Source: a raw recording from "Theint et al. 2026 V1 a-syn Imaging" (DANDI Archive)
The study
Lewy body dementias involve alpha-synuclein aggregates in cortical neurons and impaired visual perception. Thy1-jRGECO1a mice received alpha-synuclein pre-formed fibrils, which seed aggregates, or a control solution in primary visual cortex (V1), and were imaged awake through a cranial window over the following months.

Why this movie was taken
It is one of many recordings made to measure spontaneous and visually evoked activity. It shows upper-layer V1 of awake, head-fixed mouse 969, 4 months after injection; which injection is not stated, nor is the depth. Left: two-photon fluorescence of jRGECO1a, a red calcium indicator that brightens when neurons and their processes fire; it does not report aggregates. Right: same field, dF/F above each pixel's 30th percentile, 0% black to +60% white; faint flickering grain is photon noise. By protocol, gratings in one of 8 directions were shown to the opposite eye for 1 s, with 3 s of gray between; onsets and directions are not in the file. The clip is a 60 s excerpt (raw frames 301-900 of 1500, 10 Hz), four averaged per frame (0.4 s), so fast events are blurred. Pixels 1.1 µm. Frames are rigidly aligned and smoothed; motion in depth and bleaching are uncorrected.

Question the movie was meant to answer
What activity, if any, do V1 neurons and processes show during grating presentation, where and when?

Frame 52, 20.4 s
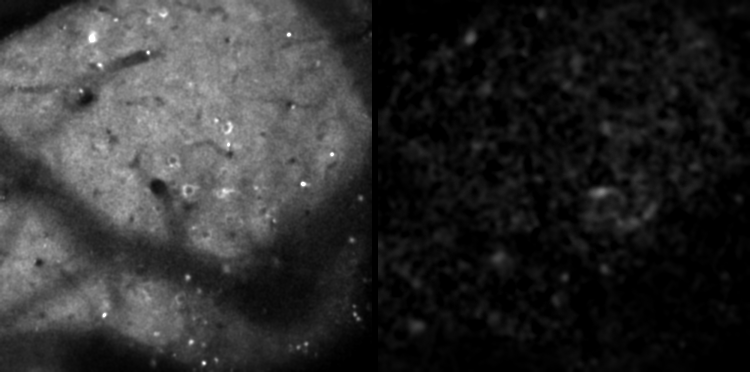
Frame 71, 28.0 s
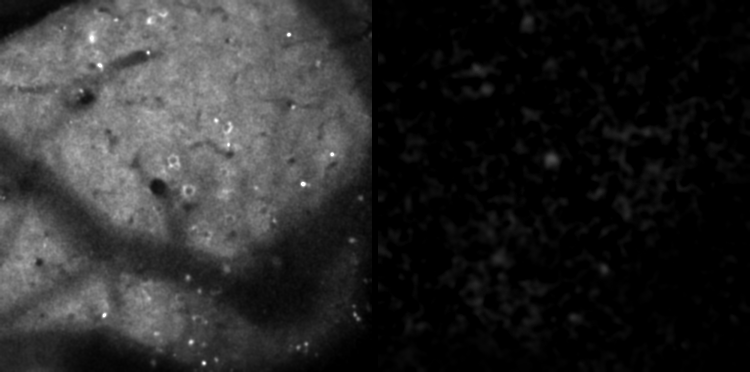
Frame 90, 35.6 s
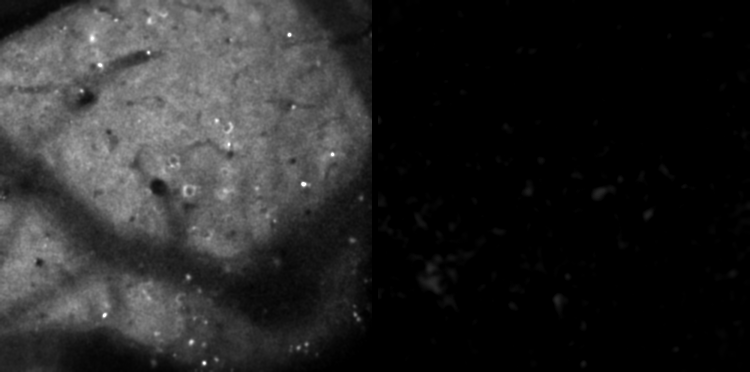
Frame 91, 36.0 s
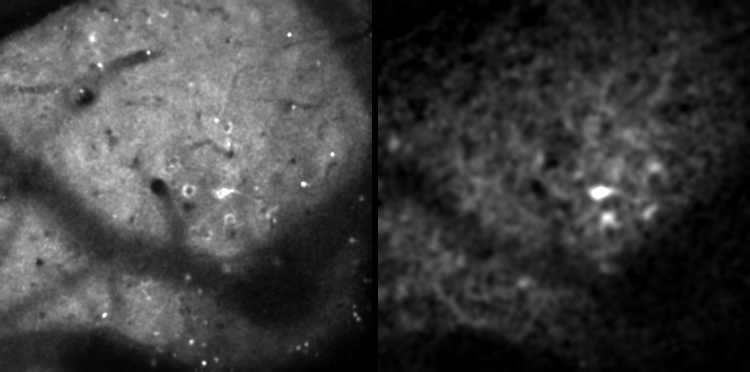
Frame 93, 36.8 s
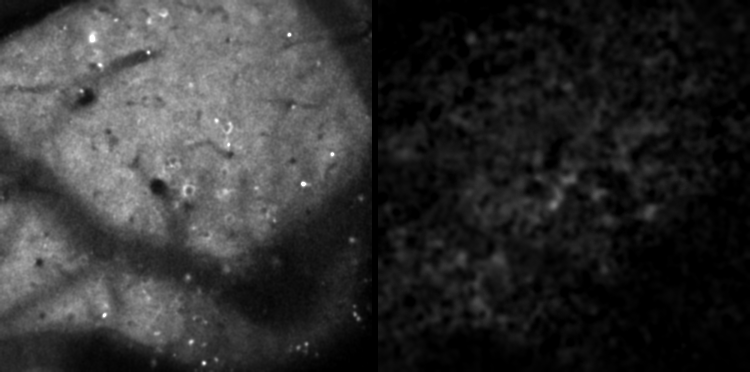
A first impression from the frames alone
The same constellation of cells returns after 32 s, which is eight 4 s cycles. Seen: at 15.2 s the ring-shaped neuron, the branched neuron and a spot below are active together against a dark neuropil, and the same three sites stand out at 47.6 s (the ring is strongest at 47.2 s by Note 13). Two rim spots plus the branched neuron with its side process appear at 13.6 s and again, more weakly, at 45.6 s. The notes also give the branched neuron at 7.6-10.0 and again at 39.2-40.8 s, and the other ring-shaped neuron at 26.4 and 58.8 s, each about 32 s apart. Background: there are 8 directions. Inference: if their order repeats, one full set lasts 32 s, so each sequence could be a direction-specific response. The broad neuropil peaks do not follow this: 3.6 versus 35.6 s, and 27.2 versus 59.2 s, are opposite. That would mean cells carry direction information while the bulk signal follows something else. The order may be random, and with few events and a common 4 s rhythm, chance matches are expected.

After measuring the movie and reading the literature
Visual cortex pattern repeats because the stimuli repeat
A small group of cells in mouse visual cortex lit up twice 32 seconds apart; one such pair is too little to prove a cycle in this recording, but three other recordings repeat clearly every 32 seconds, as expected if eight moving-stripe patterns were shown in the same order again and again.

V1 neurons prefer particular directions of motion. If eight directions follow each other every 4 s in an unvarying order, cells preferring one of them should light up together every 32 s. The question is whether the constellation at 15.2 s and again at 47.2 s is such a return.

The evidence against comes first. This clip alone does not establish a 32 s period. Once the average trial response is removed, 32 s is not exceptional (p 0.42), and 1 of 7 cycle pairs is mutually best. Similarity is high at every multiple of 4 s, slightly higher at 24 and 12 s, and more mutual best-match frames lie at 20 and 24 s than at 32 s. The decisive tests, a stimulus log or the whole recording, were not available.

Of four named episodes, one is confirmed. The ring-shaped cell, branched cell and spot below appear in both frames, which are each other's best match, at exactly 32.0 s. Two episodes are weak. One fails: the branched cell's large events are 28 s apart. Rim spots brighten on most trials and say nothing about direction. The bulk signal does not repeat at 32 s here (r 0.03), but it does in two other movies. Event matching favours 32 s, with 12 matches against 3.2 expected, though 20 and 24 s are close.

The other movies carry the conclusion. In 3 of 3 other grating movies, from three mice including this one, similarity peaks at 32.0 s above every other multiple of 4 s; 5, 6 and 7 of 7 cycle pairs are mutually best, and the result survives halving the pixels, dropping any pair and shifting the cut. One black-screen movie is flat. The other, of mouse 969, has a bump about one sixth as large (p 0.007, 2 of 7 pairs) without a 4 s rhythm; I cannot explain it and regard chance as likeliest.

Projection, averaging and excerpting are unlikely causes: four-frame averages divide the trial exactly, frames are not duplicated, and the same processing leaves a black-screen movie flat. But the 60 s excerpt allows only seven comparisons at 32 s, which limits this clip.

A fixed repeating order acting on ordinary direction-selective cells is about 95% likely for the three clear movies, 80% for this clip by analogy, and 60% for this particular pair. Tuning and stimulus identity are inferred, not seen. Ordered gratings with reproducible V1 responses are established practice (PMC8397766), as is trial-to-trial variability of single cells (PMC5519560). What remains is practical: undocumented trial structure is visible in the activity, and direction may be confounded with trial position. The biology is ordinary.

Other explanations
1) Chance among cells sharing a 4 s rhythm. For, in this clip: p 0.42; 1 of 7 pairs; 20 s and 24 s have more mutual best matches (3 each) than 32 s (2, one episode); the pair was selected after looking. Against: exact 32.0 s lag, the period that dominates the other three grating movies. 35-40% for this pair; below 5% for those three.
2) Random direction order. For: this clip's failure. Against: 5, 6 and 7 of 7 pairs in the other grating movies. Below 5% there; about 15-20% that this clip used another order.
3) Motion, duplicate frames or processing artefact. For: depth motion uncorrected. Against: minimum frame difference 2.5 grey levels, so no duplicates; lateral shift at most 1 raw pixel (record); four raw frames averaged divide the 40-frame trial exactly, so no aliasing; the same processing leaves one black-screen movie flat. About 2%.
4) Ensembles recurring spontaneously at 32 s. For: the black-screen movie of mouse 969 has a bump that survives random halves (0.019-0.047) and all cycle cuts (0.029-0.034), p 0.007, event matching z 2.9. Against: it is about one sixth of the grating effect, has no 4 s comb, 2 of 7 pairs and no mutual best frame pair at exactly 32.0 s; many tests were run. A screen left running is also possible but untested. About 5%.
5) Untuned every-trial responses. Confirmed as a component: two rim cells correlate 0.28-0.75 at all multiples of 4 s, so their return at 32 s says nothing about direction.

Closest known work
PMC8397766 (opened) is nearest: awake mouse V1 two-photon imaging, 12 grating directions presented in order, 2 s with 4 s gray, 8 repeats; reproducible responses. Same: a fixed-order set repeated at regular intervals, cells selective for one or two orientations. Differs: GCaMP6s, 12 directions (72 s per set), known order. Left as new: only that this dataset's undocumented order can be seen in the activity; nothing biological.
PMC5519560 (opened): mouse V1 layer 2/3, pseudo-random gratings; cells highly variable across identical trials, neuropil more reliable. Explains patchy recurrence of cells; differs because bulk here does not repeat at 32 s.
PMC10849505 (opened): V1 changes with learned visual sequences; not needed here.
PMC6181368 (abstract only): Thy1-jRGECO1a mice.

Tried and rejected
Plain cycle shuffles after detrending were set aside: they made both black-screen movies look significant (p 0.002 and 0.03) because detrending depresses short lags; a contrast against neighbouring lags replaced them. Restricting this clip to the core, the lower field or no rim did not rescue a 32 s effect except 1 of 12 variants (p 0.039). The 14 'partner' identifications in a check count each of 7 pairs twice, so mutual pairs out of 7 are now reported. A first ROI run failed for this clip because of a saturated constant spot, repeated in a check. Comparing orders between movies: rec_16235878 and rec_16235783 resemble each other (best r 0.73, p 0.004) but at all shifts, so this is shared lag structure, not a recovered order; this clip matched one of three (rec_16236293, r 0.50, p 0.003; others 0.62, 0.89). No order is claimed. Not possible: stimulus log, full 1500-frame recording.

